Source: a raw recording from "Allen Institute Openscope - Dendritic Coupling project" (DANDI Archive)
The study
Awake, head-fixed mice, free to run on a wheel, watch Gabor-patch sequences and natural movies, first as habituation and later with their patterns violated. The collection was made to test whether coupling between distal apical dendrites and cell bodies of layer 2/3 or layer 5 pyramidal neurons depends on how well visual input matches predictions.

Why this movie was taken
It samples natural movies in their habitual forward direction. Female mouse 655580 (Rbp4-Cre;Camk2a-tTA;Ai93, 108 days old), posteromedial visual area; GCaMP6f in layer 5 pyramidal neurons, brighter when calcium rises with activity. Two simultaneous two-photon planes: left, nominal depth 13 µm, aimed at apical dendrites; right, 357 µm, aimed at cell bodies. A bright cell can ghost at the same spot in the other panel. Movies: 'flower' 0.7–9.7 s, 'Touch of Evil' 10.7–19.8 and 20.8–29.8 s, 'flower' 30.8–39.8 and 40.8–49.8 s, with 1 s blanks between. Recorded running speed is 0 throughout. 160 frames over 50.12 s, about 0.31 s each (three 9.5 Hz frames averaged); motion-corrected and denoised; contrast fixed, set separately per panel; scale not recorded.

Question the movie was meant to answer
Does calcium activity change in either plane, where and when, and is any change related between planes or to the movies?

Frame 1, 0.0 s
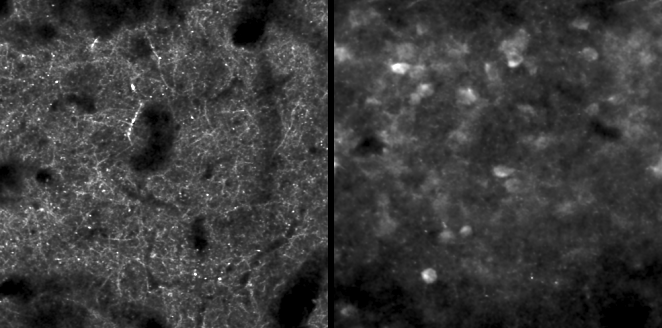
Layer 5 pyramidal neurons of the posteromedial visual area are being sampled at two ends of the same cell type. Their somata lie deep and send apical dendrites up to layer 1, where tufts branch just beneath the pia. In other work, layer 1 tufts receive much long-range feedback, basal dendrites receive more local and feedforward input, and tuft calcium spikes or back-propagating action potentials can link the two compartments. GCaMP6f reports the resulting calcium, lagging and outlasting the spikes. The experiment asks whether that linkage depends on how predictable the visual input is; this clip covers only familiar forward movies in a stationary mouse.

At this moment, just before 'flower' begins, the superficial plane holds a dense mesh of fine processes and puncta, with a few brighter dendritic stretches beside a large dark gap, probably a blood vessel. The deep plane holds scattered somata over hazy neuropil; one in the close-up is clearly brightest, and several neighbours are moderately bright. Those cells may be active or may simply express more indicator or sit better in focus, so a single frame cannot establish firing. Nor can it assign any tuft branch to a particular soma, since the connecting trunks are not imaged.

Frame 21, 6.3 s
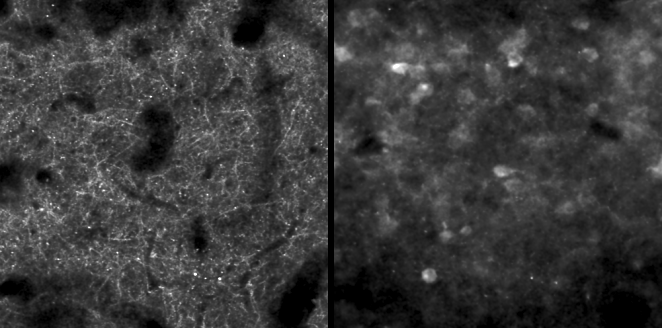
Layer 5 neurons are firing sparsely and one after another, with no population-wide response to 'flower'. The bright dendritic stretches beside the presumed vessel have faded by 0.9 s, so they were carrying a calcium transient that began before the movie, not just high expression. A blurred soma almost directly beneath them dims over the same second with the same time course. That fits one neuron active at both ends, although the trunk is unseen and coincidence or some optical crosstalk remains possible.

During 'flower', one upper soma flares strongly at 2.2 s, probably in a spike burst, and is mostly decayed by 3.2 s, when its neighbour brightens instead. A cell at the lateral edge follows at 5.4 s. The strongest layer 1 signal comes at 2.5 s, when a long lower tuft branch and a dim lower soma peak together and decline over the next frames. They lie more than a third of the field apart, so the pairing is a guess.

Several steadily bright cells, including the round lower one, barely change, which favours high baseline indicator over firing. Any link to movie content needs the later 'flower' repeats.

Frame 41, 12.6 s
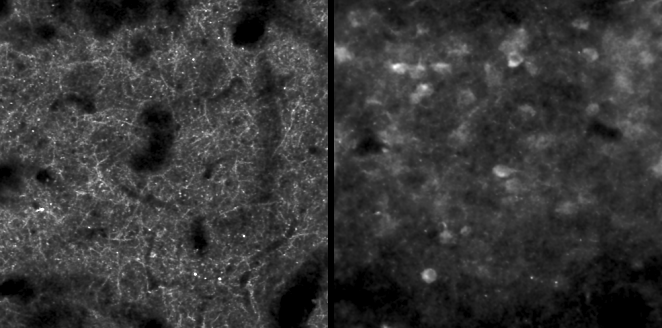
Layer 5 firing becomes stronger but stays confined to a few cells. Late in 'flower', at 9.5 s, one soma in the upper row and another in the corner flare together. The upper-row soma dims to about a third of its peak in the blank, then flares again at 11.3–11.7 s, within 1 s of the start of 'Touch of Evil', and is fading at 12.6 s. This suggests two separate spike bursts rather than one prolonged response, and activity during both movies gives no evidence of selectivity for either. A soma just above the ring-shaped cell also fires at 11.7 s, briefly.

Some tuft branches share these moments. Fine processes above the corner soma light with it at 9.5 s; their thin shape differs from the soma's, so one neuron active at both ends is possible, though crosstalk is not excluded. At 11.7 s, branches below the large vessel and an oblique, beaded process in the deep plane brighten, then fade within a second, but sit away from the flaring somata, so their parent cells are unknown. A small superficial bright patch persists at 12.6 s; its faint deep counterpart is probably a ghost.

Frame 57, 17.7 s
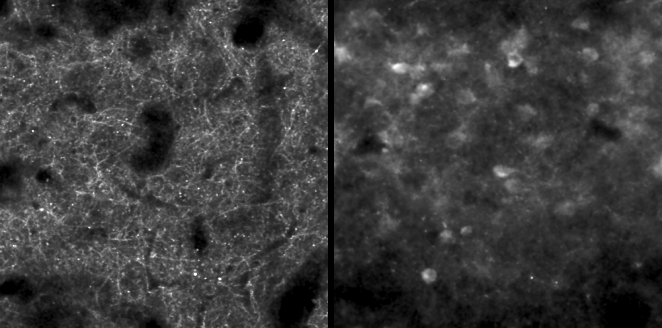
Layer 5 firing stays sparse through the middle of 'Touch of Evil', passing to different cells. The upper-row soma's earlier flare has decayed by about 14 s. A blurred, probably slightly out-of-focus cell in the lateral haze fires twice, at 12.9 s and more strongly at 14.8 s, and is back near baseline by 16.4 s. At 16.7 s, two well-separated somata, one in the pair below the upper row and a blurred one nearer the centre, rise together modestly and have largely faded by 17.7 s. Such short transients fit brief spike bursts. The joint flare could reflect shared input or coincidence, and the repeat about 10 s later will test any link to the movie.

In layer 1, the small bright patch is gone by 13.6 s, which supports a transient. A short process near the lateral edge lights at 16.7 s and remains bright at 17.7 s. It lies far from both flaring somata and outlasts them, so it may be local dendritic activity or belong to an unseen cell. Most of the tuft mesh is unchanged.

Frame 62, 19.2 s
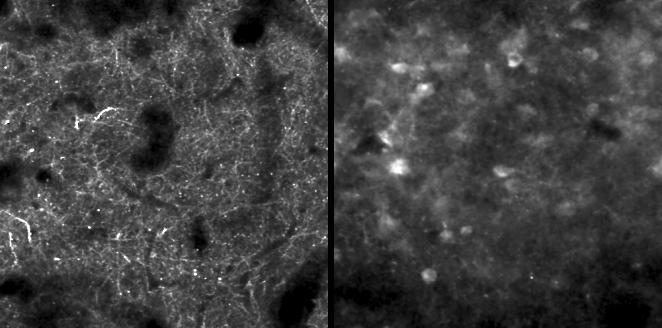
A layer 5 neuron has probably just fired a strong burst engaging both its soma and much of its tuft, the clearest candidate so far for coupling between compartments. At 18.9 s neither site stands out; by 19.2 s a soma below the small dark gap flares, and several long tuft branches and scattered fragments brighten in the same frame. The branches surround that soma's lateral position, as a spreading apical tuft would, and their shapes do not match the soma, so crosstalk cannot easily explain them. Shared ancestry remains a guess without the trunk. The 0.31 s sampling cannot tell whether a tuft calcium spike drove the soma, back-propagating spikes invaded the tuft, or both occurred. A process beside the gap also lights, either this cell's dendrite or a neighbour's.

Smaller events come first: a compact spot in the deep plane peaks at 18.3 s, and a short tuft segment lights at 18.6 s. The burst falls about 8.5 s into 'Touch of Evil', so the matching repeat is near 29.3 s.

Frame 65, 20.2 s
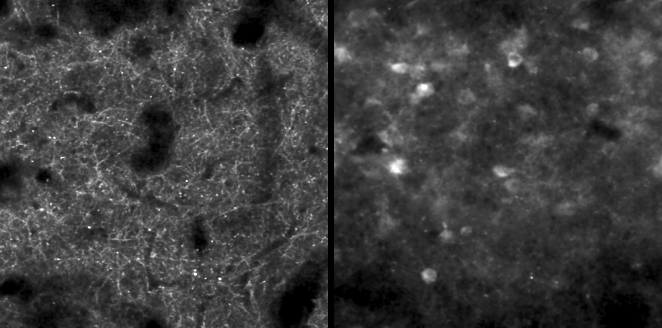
The layer 5 burst is winding down, with calcium clearing from the tuft before the soma. The long tuft branches are still bright at 19.5 s but almost gone by 19.9 s, while the soma below the gap peaks at 19.5 s and is still fading at 20.2 s. Thin dendrites have little volume for their membrane, so they probably extrude calcium faster; the soma may also have kept spiking after the tuft stopped. The staggered decay weakens the case for crosstalk, but does not show that the tuft led, and it would look the same if some branches belonged to other cells. The process beside the gap has lost most of its calcium by 19.9 s, on the tuft's schedule rather than the soma's, as expected of a thin dendrite of this cell or of a neighbour.

A second soma, above it, flares at 19.5 s and declines by 20.2 s without a clear new tuft partner nearby. A tuft process in the far corner peaks in the same frame, but is too distant to pair with confidence.

Both somata peak just before 'Touch of Evil' ends and no new burst follows in the blank, so this was not an offset response. The second soma's matching repeat is near 29.6 s.

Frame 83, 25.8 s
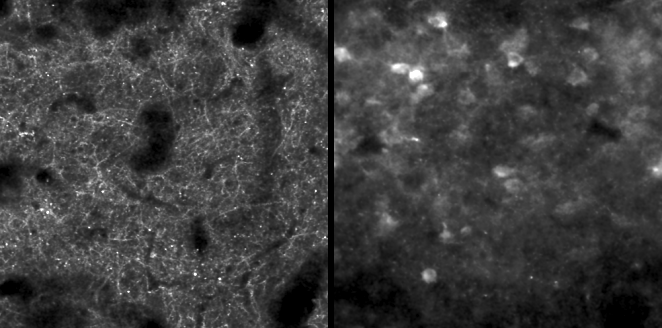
Layer 5 firing continues into the second 'Touch of Evil' as a relay of brief bursts in individual neurons. The soma below the gap is near baseline by 21.8 s, ending its burst. The second soma, which had largely recovered, flares anew at 22.1 s, this time without the soma below the gap, and decays over about 2 s. A cell at the edge then fires twice, at 23.3 s and 24.6 s, and is nearly quiet by 25.8 s, when several others brighten: one just above the second soma, one higher up, and more weakly a blurred cell toward the lateral haze. The upper-row cell that flared at 11.7 s stays dim near its matching moment, and the cell that fired at 14.8 s does not fire at its own, so neither is a repeat.

In layer 1, the main event comes at 25.2 s: a kinked branch near the lateral edge, small fragments beside it and a separate segment at the upper edge light in one frame and fade in the next. Their shared timing suggests one neuron's tuft. A faint, blurred deep patch beneath them rises too and could be its out-of-focus soma, or partly a ghost. A few puncta light at 22.1 s and a short process at 25.8 s, when a thin deep process beside the gap also brightens; no flaring soma underlies these.

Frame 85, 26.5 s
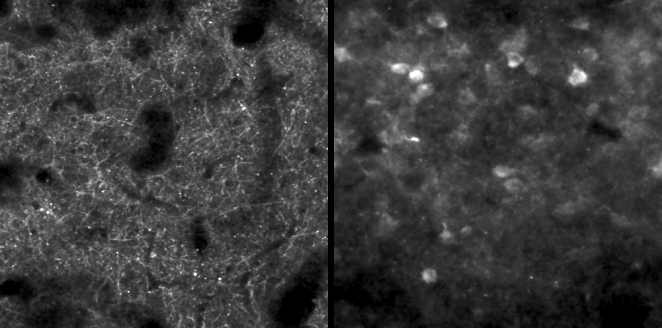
A layer 5 neuron near the lateral haze, the cell only weakly bright at 25.8 s, now fires a strong burst. Its soma jumps within one frame at 26.2 s and stays bright at 26.5 s. It lies well apart from the lateral-haze cell that fired during the first 'Touch of Evil' and was silent at that time, so this is no repeat of that event.

Meanwhile, calcium clears from the highest soma and the edge cell, while the cell just above the second soma stays bright through 26.2 s before starting to decline. These two upper cells and the new one rose within a frame of each other, so they may share an input, although each then decays on its own schedule.

In layer 1, a short cluster of puncta lights at 26.5 s, displaced slightly from the new soma's lateral position, so it is no simple ghost. It could be that cell's tuft, invaded after the soma fired, or a neighbour's. The process near the opposite edge has faded. The thin deep process beside the gap has strengthened without an obvious flare in a nearby soma, consistent with activity in a dendrite of an unseen cell.

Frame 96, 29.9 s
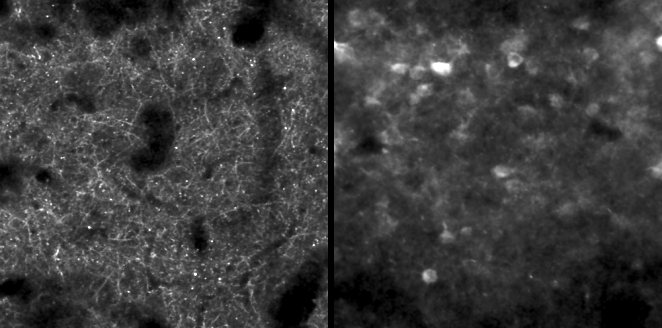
Layer 5 firing lapses, then returns in several cells as the second 'Touch of Evil' ends. By 27.1 s the soma near the lateral haze and the one above the second soma have dropped close to baseline, and the thin deep process beside the gap has faded. These short decays fit brief bursts. An oblique deep process then lights at 27.1 s, and the tapering soma it runs into follows, peaking at 27.4–27.7 s and fading by 28.4 s. The process is therefore probably that cell's own dendrite, filling faster than its larger soma.

The repeat does not reproduce the first showing. Neither the joint flare of 16.7 s nor the soma-and-tuft burst of 19.2 s recurs near its matching time, so those events were probably not reliably driven by the movie.

By 29.9 s the upper-row soma that fired at 9.5 and 11.7 s fires very strongly again, along with cells at both edges. One edge cell was already rising at 29.3 s, arguing against a pure offset response. Short tuft stretches peak at 29.6 s, in the same frame as that edge cell but far from it, so shared ancestry is possible but unproven.

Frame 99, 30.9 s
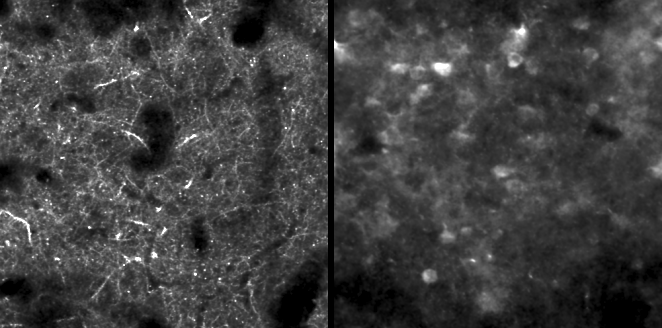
Layer 5 tufts now light across much of layer 1, in more places than at 19.2 s, while few somata in the deep plane join them. At 30.6 s thick branches on both sides of the large presumed vessel, a forked process at the upper edge and several lower segments brighten together. By 30.9 s a long lateral-edge branch and an upper process follow. Many of the first set share one time course, as branches of a single broad tuft usually do in other work (PMC6974354). The lateral-edge branch peaks a frame later and was also lit at 19.2 s, when this set was dark, so at least two neurons are probably involved. The soma below the small dark gap, active at 19.2 s, is silent now, which weakens the case that this branch is its own.

A blurred deep soma beneath the lower cluster rises from 30.6 s and is the best parent candidate for the first set. A soma above the ring-shaped cell flares at 30.3–30.6 s near the forked process, but it also fired at 11.7 s with that fork dark. Two small deep spots match superficial patches and are probably ghosts.

The tuft event begins before 'flower' starts at 30.8 s, so its onset cannot drive it; a delayed response to the preceding movie's end remains possible. The upper-row soma stays bright, while one edge cell fades.

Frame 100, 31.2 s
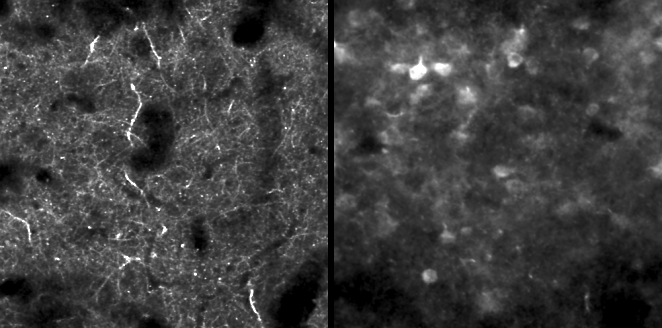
Two layer 5 neurons burst at once as layer 1 activity passes to a different set of tuft branches, and the dimmer neuron is the likelier parent of that set. In the upper row, a soma that was a dim ring at 30.9 s becomes the brightest in the plane within one frame, and calcium also fills a short proximal dendrite, which could be a tilted apical trunk. A blurred soma below and beside it brightens more modestly, while the neighbouring upper-row cell keeps declining.

In layer 1, the branches that lit first on both sides of the large vessel fade as long new stretches light beside and below it, near the upper edge and in a far corner. The stretches beside the vessel and near the upper edge are those that were bright at 0 s, and the same blurred soma was bright then too, whereas the upper-row neuron was not. The upper-row neuron also burst at 26.2 s without these branches. Recurrence with the same soma makes the blurred cell and this tuft a strong soma–tuft candidate, though the trunk is unseen. The far-corner branch was dark at 0 s and is harder to assign; its faint deep match is probably a ghost.

The bursts come about 0.4 s into 'flower', so an onset response is possible, but the 0 s event preceded a movie; the next repeat, near 41.2 s, will test it.

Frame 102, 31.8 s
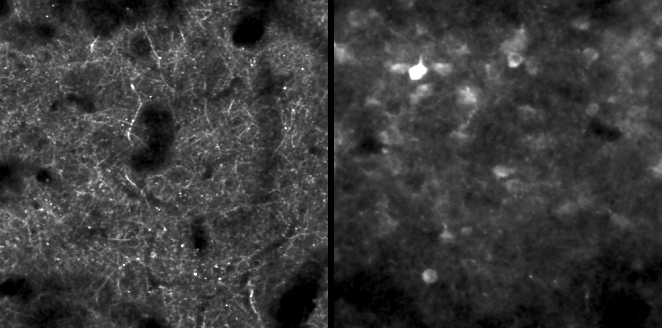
The blurred soma and the tuft branches beside the large vessel rise and empty together, which strengthens the case that they are one neuron. The soma peaks at 31.5 s with the branches and both are falling at 31.8 s, the branches to less than half and the soma to about 60% of peak. That is the order of clearance expected when thin dendrites extrude calcium faster. The same soma and branches faded together just after 0 s.

The upper-row neuron behaves differently. Its soma brightens further at 31.5 s and remains at the display ceiling at 31.8 s, so continued spiking cannot be separated from slow decay. Its short proximal dendrite peaks at 31.5 s and is already dimmer. It has no tuft of its own that can be picked out, since the branches lit now follow the other cell.

The lateral-edge branch is gone by 31.5 s, while the branches beside the vessel, near the upper edge and in the far corner stay bright and then fall together. This shared timing makes one neuron, or a few driven together, more plausible for that set than the turnover alone suggested. The neighbouring upper-row cell keeps fading and no new cells join, so 'flower' has not recruited a broad response.

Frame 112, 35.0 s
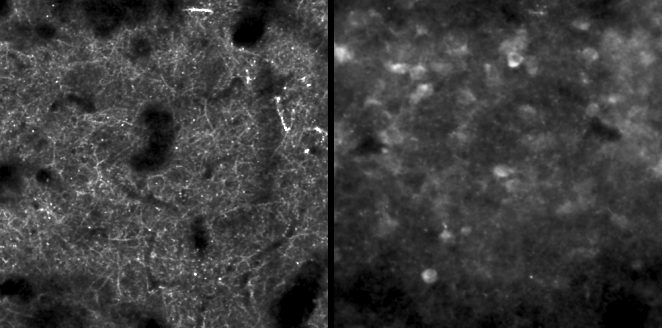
Layer 5 firing subsides after the upper-row burst, then a strong dendritic event erupts in layer 1 with no comparably bright soma in the deep plane. The bursting soma, still at the display ceiling at 31.8 s, is much dimmer by 32.5 s and near its resting ring by 32.8 s, so its spiking had probably stopped around 31.8 s. The remaining tuft branches have emptied too. A tapering cell near the lateral edge, the one that fired with its short process at 27.4 s, fires briefly at 32.5 s and is quiet by 33.4 s.

Layer 1 puncta and a short lateral-edge process light weakly around 33.4–34.4 s. By 35.0 s, a kinked branch, nearby fragments and a separate upper-edge segment are very bright. The same set lit together, more weakly, at 25.2 s, so these pieces are probably branches of one tuft firing as a unit rather than independent local spikes. A soft, rounded deep patch below the branches brightens on both occasions, more when the branches are brighter. It is broader than the superficial fragment above it, so it could be this neuron's out-of-focus soma, although ghosting contributes. The deep streak matching the upper segment is probably a ghost. The event comes about 4.2 s into 'flower', and the earlier one came 4.4 s into 'Touch of Evil', so specific content is an unlikely cause; 45.0 s will test repetition.

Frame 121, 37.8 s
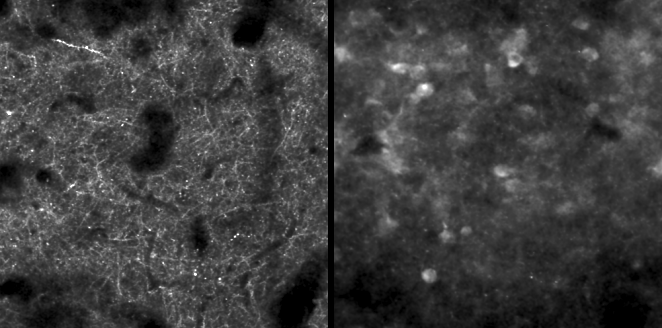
Layer 5 activity switches from tuft signals to a burst in a soma with no visible tuft partner, then to a possible paired event. The strong layer 1 branches dim at 35.3 s and are gone by 35.9 s, so that dendritic calcium cleared within about a second. At 36.6 s a soma well below the small dark gap flares strongly, along with an edge cell. It lies lower than the cell that burst at 19.2 s, which stays quiet now, so these are two different neurons. The lower soma fades through 36.9 s and is close to baseline by 37.8 s, while layer 1 above it stays unchanged. Its spikes may not have invaded the tuft, as often happens with smaller somatic events in other layer 5 neurons (PMC6974354), or its tuft lies outside the thin plane.

By 37.8 s one of the pair of somata below the upper row has brightened, and so has the hazy neuropil beside the gap. An oblique process running between them stands out. It also lit at 19.2 s, before that soma flared, and stayed dark during the soma's burst at 22.1 s, so it probably belongs to a cell nearer the gap. A long tuft branch lights in layer 1 with the haze, so shared ancestry is plausible but untested. A small lateral patch with a faint deep match is probably ghosting.

The matching 'flower' moments come near 46.6 and 47.8 s.

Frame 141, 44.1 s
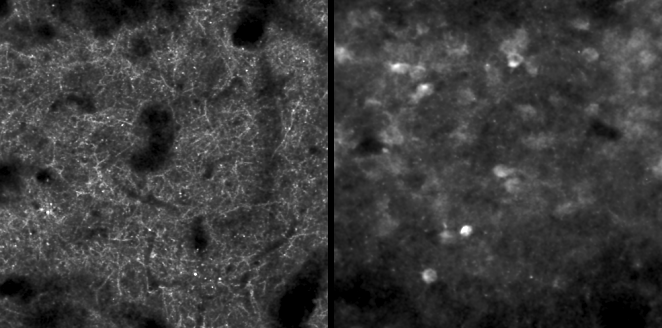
The layer 5 neuron below the small dark gap bursts again, its first strong burst since 19.2 s, and once more the second soma above it fires alongside. Both rise at 39.4 s; the soma below the gap dips slightly, then peaks at 40.0 s. Several thin layer 1 branches near its lateral position light only with that larger peak. If they are its own, the tuft was engaged by the stronger part of the burst and not by its start, but the branches that lit at 19.2 s mostly stay dark, so their parentage is doubtful. The tuft signal is gone and the soma at about a third of its peak by 41.0 s. The burst begins about 0.4 s before 'flower' ends, as the 19.2 s burst began before its movie ended, so image offset cannot have triggered either.

The haze beside the gap and the long tuft branch of 37.8 s had peaked together at 38.1 s and faded. No upper-row soma is near ceiling around 41.2 s and the vessel-side branches stay dark, so the events after the previous 'flower' onset are not repeated.

A short lateral-edge process lights at 41.3 s. The second soma fires again at 42.2 s, now without the soma below the gap but with an edge cell. A blurred central cell follows at 43.5 s; it is not the one active at 16.7 s. By 44.1 s these have largely faded and a small lower soma fires; the layer 1 puncta lit then are too distant to pair with it.

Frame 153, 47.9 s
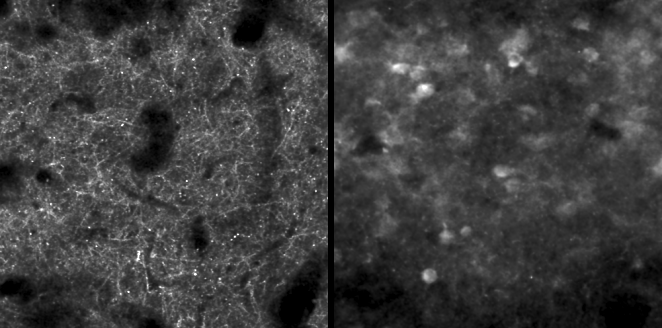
Layer 5 firing keeps passing between small sets of neurons, ending in another layer 1 signal without a bright soma beneath it. The small lower soma empties by 45.4 s, while a blurred cell beside the deep dark gap flares at 44.8 s and is back to baseline by 45.4 s. At 46.0 s an upper-row soma and a cell at the upper edge fire together, with a weaker rise in the cell near the lateral haze. The same three fired together at 25.8–26.2 s, about 5 s into 'Touch of Evil'; now they fire about 5 s into 'flower'. Recurrence across different movies suggests a shared input rather than specific images, although similar latency or chance could also explain two events. They have largely decayed by 46.7 s, as expected of brief bursts. A short layer 1 process lights then, too far to one side to pair confidently.

The strong dendritic event of 35.0 s is not seen at 44.8 or 45.4 s, and the lower soma that burst at 36.6 s is quiet at 46.7 s. At 47.9 s one of the pair below the upper row brightens modestly, near the movie moment of its 37.8 s flare, but it also fired at many other times, so coincidence is plausible. Lower tuft segments light simultaneously, while the somata nearest their lateral position stay quiet, suggesting an unimaged parent or local dendritic activity.

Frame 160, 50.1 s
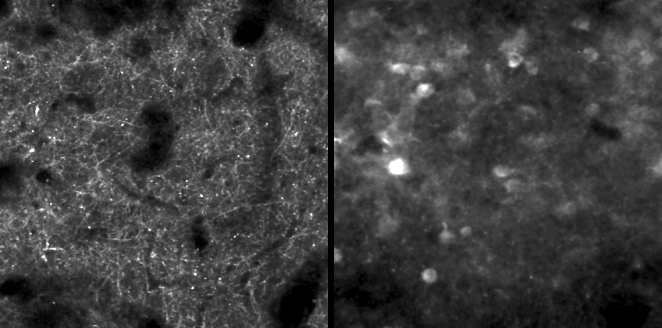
Two layer 5 neurons give the clip's closing candidates for soma–tuft coupling. At 48.2 s a soma above the upper row flares together with upper layer 1 branches close to its lateral position; both are bright at 48.5 s and have largely cleared by 49.2 s. These upper branches were dark at 40.0 s, when this soma was also quiet. The branches look nothing like the round soma, so one neuron active at both ends is plausible, though the trunk is unseen. A second group of branches, farther toward the edge and beside the upper vessels, peaks a frame later. These were also lit at 40.0 s with this soma silent, so they probably belong to another neuron, perhaps one near the gap, where the deep haze is slightly raised.

The second soma, of the pair below the upper row, then bursts at 49.5 s with no clear tuft partner. By 50.1 s the soma below the small dark gap fires very strongly, with the process beside the gap lighting as it did at 19.2 s. Nearby layer 1 fragments brighten, but they and the soma's haze had already risen slightly at 49.8 s, so which led is unresolved. These two somata also fired within about half a second of each other near 19.3 and 39.5 s, so they may share an input. All three episodes fall close to a movie's end, the first two beginning before it. Two other endings, at 9.7 and 29.8 s, passed without a burst below the gap, so a link to movie endings remains only suggestive.

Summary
Layer 5 pyramidal neurons integrate inputs to basal dendrites and to layer 1 tufts; in other work, back-propagating spikes and tuft calcium spikes link the two. Here GCaMP6f shows sparse activity, passing as brief bursts between individual somata or small sets, while layer 1 branches light in short episodes. No population-wide response accompanies any movie. The best soma–tuft candidate is a blurred soma and the branches beside the large vessel, bright together at 0 s and again, as the same branches and soma, at 31.2–31.8 s. At 19.2 s a soma below the small dark gap and several tuft branches become active together, but one of these branches lights again at 30.9 s with that soma silent. At 30.6 s a wide set of tuft branches lights with a blurred deep soma, just before the vessel-side set takes over and an upper-row soma bursts. A lateral tuft set fires as a unit at 25.2 and 35.0 s, above a faint deep patch. At 48.2 s another soma flares with nearby upper branches. The soma below the gap bursts again at 40.0 and 50.1 s; a different, lower soma fires at 36.6 s.

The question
The movie answers partly. Calcium clearly changes in both planes: somata at 2.2, 29.9, 31.2 and 50.1 s, and tufts at 19.2, 30.6–31.5 and 35.0 s. Some changes are related between planes, best for the vessel-side branches and blurred soma (correlation above 0.9, resting on two events) and for the upper branches at 48.2 s. Unseen trunks and 0.31 s sampling leave parentage and direction unresolved, and matching spots may be ghosts. A link to the movies is not established: somatic activity was no more alike between repeats of one movie than between different movies, the joint event at 19.2 s did not recur near 29.3 s, nor the 35.0 s event near 45.0 s. One soma fired around three of five movie endings, which is only suggestive. With forward movies only, effects of violated predictions cannot be assessed.

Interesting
1. One blurred soma and the vessel-side branches rise and fall together at 0 and 31.2–31.8 s, while a brighter upper-row soma that bursts at 31.2 s is silent at 0 s and bursts at 26.2 s without them. The brightest coincident soma is therefore not necessarily the parent. Confidence is moderate for one neuron: only two events, and the trunk is unseen. A stack tracing the trunk would settle it.

2. The lateral tuft set of 35.0 s also fired, more weakly, at 25.2 s, both times with a faint deep patch beneath it. An out-of-focus parent is now likelier than a purely local dendritic spike, fitting other work in which almost all tuft events had a somatic partner (PMC6974354). Confidence is low to moderate because ghosting adds to the patch. Imaging a few planes around the soma would distinguish these.

3. Small sets of somata fire together repeatedly in different movies: the soma below the gap with the second soma near 19.3, 39.5 and 49.5–50.1 s, and three upper cells at 26 and 46 s. They may share an internal or arousal-related input. The first pair's events fall near movie endings but two begin before the end, so anticipation or chance is likelier than image offset; confidence is low. Many repeats with randomised clip lengths and pupil tracking would test this.

